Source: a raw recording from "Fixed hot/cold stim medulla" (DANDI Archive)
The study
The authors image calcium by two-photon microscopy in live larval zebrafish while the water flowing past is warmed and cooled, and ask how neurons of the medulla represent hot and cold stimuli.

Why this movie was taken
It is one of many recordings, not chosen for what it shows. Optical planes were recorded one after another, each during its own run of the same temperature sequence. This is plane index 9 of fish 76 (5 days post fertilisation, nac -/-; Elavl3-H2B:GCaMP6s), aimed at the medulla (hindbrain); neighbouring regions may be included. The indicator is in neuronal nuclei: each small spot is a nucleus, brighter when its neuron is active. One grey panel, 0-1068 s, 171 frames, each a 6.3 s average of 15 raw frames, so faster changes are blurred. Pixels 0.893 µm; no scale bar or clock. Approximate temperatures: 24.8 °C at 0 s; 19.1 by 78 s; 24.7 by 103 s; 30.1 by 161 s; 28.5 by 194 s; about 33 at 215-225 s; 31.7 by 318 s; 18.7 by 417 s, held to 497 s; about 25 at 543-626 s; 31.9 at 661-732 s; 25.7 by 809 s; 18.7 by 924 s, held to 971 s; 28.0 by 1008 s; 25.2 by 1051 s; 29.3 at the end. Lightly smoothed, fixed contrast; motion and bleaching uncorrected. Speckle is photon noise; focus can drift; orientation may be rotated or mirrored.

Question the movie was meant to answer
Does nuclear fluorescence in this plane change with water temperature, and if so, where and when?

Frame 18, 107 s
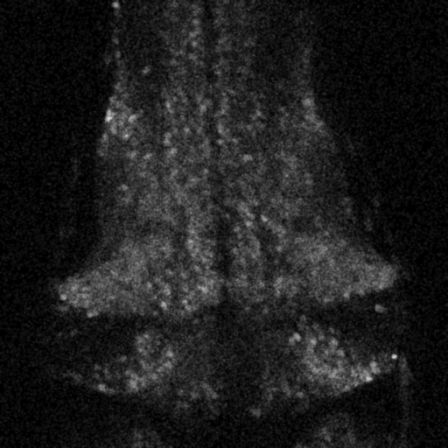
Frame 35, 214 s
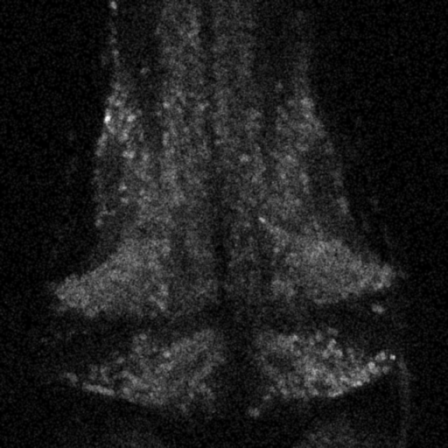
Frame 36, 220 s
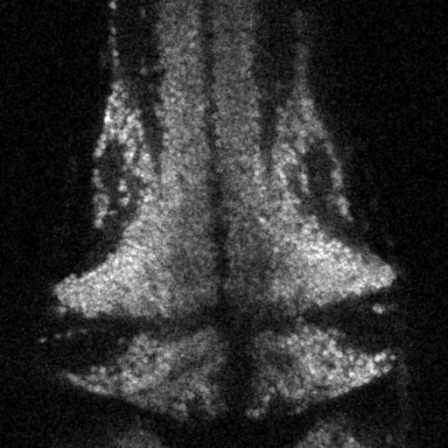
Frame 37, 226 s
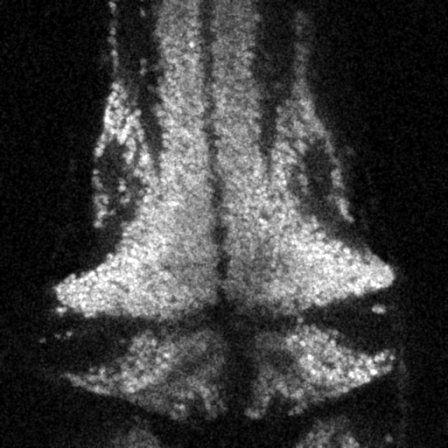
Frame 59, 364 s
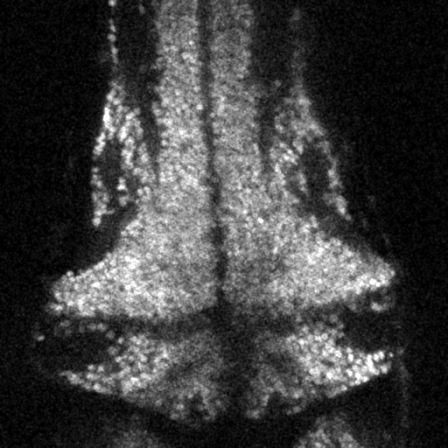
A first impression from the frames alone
Near-global, all-or-none calcium surge near the heat peak. Seen: between 214 and 226 s almost every visible nucleus goes from dim to bright within one or two 6.3 s frames, after minutes of quieting during warming. A second surge follows at 666 s, near 32 °C, but none at about 30 °C (161 s) or at 28-29 °C near the end. Inference: this looks like a threshold event recruiting all cells, not graded tuning. Candidates are a heat-induced (febrile-like) seizure, spreading depolarization, or a maximal arousal/escape state. If pooled with other fish, one such larva could dominate a 'hot neuron' map. My notes report similar surges in another plane of this fish and none in four other fish, so it may be specific to this larva.

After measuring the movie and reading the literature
Heat sets off near-global calcium surges in one larva
In one young zebrafish, all four periods of water held near 32-33 °C (two in each of two recordings) made nearly every nerve cell in view light up within seconds and stay bright for minutes, once as a clear travelling wave, which fits a spreading collapse of cell voltage or a seizure leading into one, though no voltage, heartbeat or oxygen was measured.

Depolarization itself was not measured: there is no electrical, heart or oxygen record, and the raw 0.42 s frames were not available. What is seen is calcium-indicator brightness, averaged over 6.3 s.

In fish 76, 4 of 4 hot holds in two planes produced a near-global brightening. Plane 9 rose over threefold across frames 34-37 and again across 105-109 with a flat background. Among nuclei picked before each surge, 80-94% rose at least 1.8-fold; spots picked from the movie mean gave 95-99%, an overestimate. Milder warm steps recruited 2-13% in plane 9.

A focus change was the artefact to fear, because heat moves the plane in fish 90 and the gaps in fish 76 look sharper after the surge. No pre-picked nucleus dimmed in any of the four surges; the same test in fish 90 found 81% dimming. The fine pattern does change (correlation 0.44-0.68, against 0.80-0.89 before the surge), so a small depth shift may ride on the rise. Averaging cannot create the rise, but it does blur order and bursts.

Plane 9's second surge is a travelling front, from the presumed caudal edge at 667 s to the presumed cerebellar edge 10 s later, 28 µm/s or 1.7 mm/min. The other three are faster or poorly resolved and take other directions; plane 7 starts in the rostral structure. Timing also depends on dwell: about 18 s after 30.5 °C twice in plane 9, but 35 and 64 s in plane 7.

The bright state lasted 157-295 s while cell-to-cell contrast flattened, then recovered. PTZ seizures with a nuclear GCaMP6s line have a median peak of 21 s, and mouse spreading depolarization moves at about 2.2 mm/min. Duration, recruitment and recovery favour spreading depolarization, but speed supports it in only one event of four. The plane 7 ramp, fast spread and a dip with re-rise in plane 9 keep a seizure, alone or as trigger, seriously open. Cold brightening also lengthens the plateau.

None of four other fish did this, but only fish 88 is a clean match for both hot holds. Fish 71's short cold surge faded in about 13 s. Whether fish 76 is unhealthy or simply more sensitive is untested.

This is a new case of a known kind. PMC11790490, which I opened, cites heat-linked brain-wide waves in larval zebrafish; the original was unreadable. A hindbrain-first wave follows cardiac arrest. Mild heat, recovery and repetition may be new, in one fish. The record does not mention it and no paper was found. Pooled as 'hot neurons', this larva could mislead.

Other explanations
(1) Heat-induced seizure, alone or leading into depolarization, about 33%. For: fast or near-synchronous recruitment in 3 of 4 events, pre-surge ramp and rostral lead in plane 7, re-rise in plane 9 event 2; PTZ ictal waves also run caudal to rostral. Against: PTZ ictal peaks with nuclear GCaMP6s have a median duration of 21 s, 7-14 times shorter; but 6.3 s averaging would blur repeated bursts into a plateau, so this is not decisive. Missing test: the raw 0.42 s frames.
(2) Terminal or anoxic depolarization in a dying fish, about 5%. Against: recovered and repeated twice in each of two runs. A sick but surviving fish is not excluded and overlaps the main explanation.
(3) Maximal arousal or struggle, about 5%. Against: one comparison only, fish 71 at about 967-980 s in the cold: 27% of nuclei rise 1.8x and it fades in about 13 s.
(4) Focus change, gain step or temperature-dependent indicator brightness, about 2%. For: heat does move the plane in fish 90, the lateral gaps in fish 76 look sharper after the surge, and the fine pattern before and after matches less well (patch correlation 0.68, 0.64, 0.50, 0.44) than before-before (0.80-0.89). Against: no nucleus or tissue falls in any of 4 surges, the gaps brighten rather than darken, background flat, while fish 90 gives 81% falling. A small z shift on top of the rise is not excluded.
(5) Graded hot tuning, under 1%: no step at 30 °C, variable latency.

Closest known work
Nearest opened: PMC11790490 (passages), electrical stunning of larval zebrafish with slow brain-wide calcium waves; it says waves akin to spreading depolarization occur in heat-induced neural dysfunction, citing Andreassen et al. 2022. Same: larva, brain-wide calcium wave. Differs: trigger is electrical and ends in loss of brain signals.
Andreassen et al. 2022 PNAS, PMC9522358 (tried, a check, not in the open collection; not read): by title, brain dysfunction during warming linked to oxygen limitation in larval zebrafish. From memory, untested, it warmed to the upper thermal limit, near 40 °C.
PMC5583756 (passages): after cardiac arrest a calcium wave starts in hindbrain and spreads rostrally in 15 of 26 larvae, latency about 1800 s, linked to cell death. Same: hindbrain-first, as in 1 of our 4. Differs: arrest, not heat.
PMC9139036 (passages): PTZ seizures with nuclear GCaMP6s, median ictal peak 21 s. Differs: drug, shorter.
PMC10445687 (passages): spreading depolarization after hyperthermic seizure in Scn1a mutant mice, 2.2 mm/min; none in wild-type littermates.
PMC12540463 (passages): potassium-induced spreading depolarization in ex vivo zebrafish tectum; no heat.
PMC11471146, PMC12158752 (opened): cite Andreassen only. PMC5013167 unavailable.
Left as possibly new: milder heat (32-33 °C), recovery and repetition in one animal.

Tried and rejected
Gain or laser step: background flat and front moves. Plane change: not the cause, because nothing falls in 4 of 4 surges while fish 90 shows 81% falling. In-plane shift alone could not have shown this; it was 0.4 px in event 1 and up to about 1.5 px in event 2, and my earlier 'about 1 px' was too low. Fixed temperature trigger: rejected. Single origin: not supported. Speed as general support for spreading depolarization: narrowed to 1 of 4 events. First integral-based onset map: gave distorted late values because of the dip, replaced by half-maximum crossing. 95-99% recruitment: reduced to 80-94% with unbiased picking. Other fish are not silent in heat: 26-37% of spots rise 1.8x in fish 90 and 88, but with plane movement or falling cells as well.

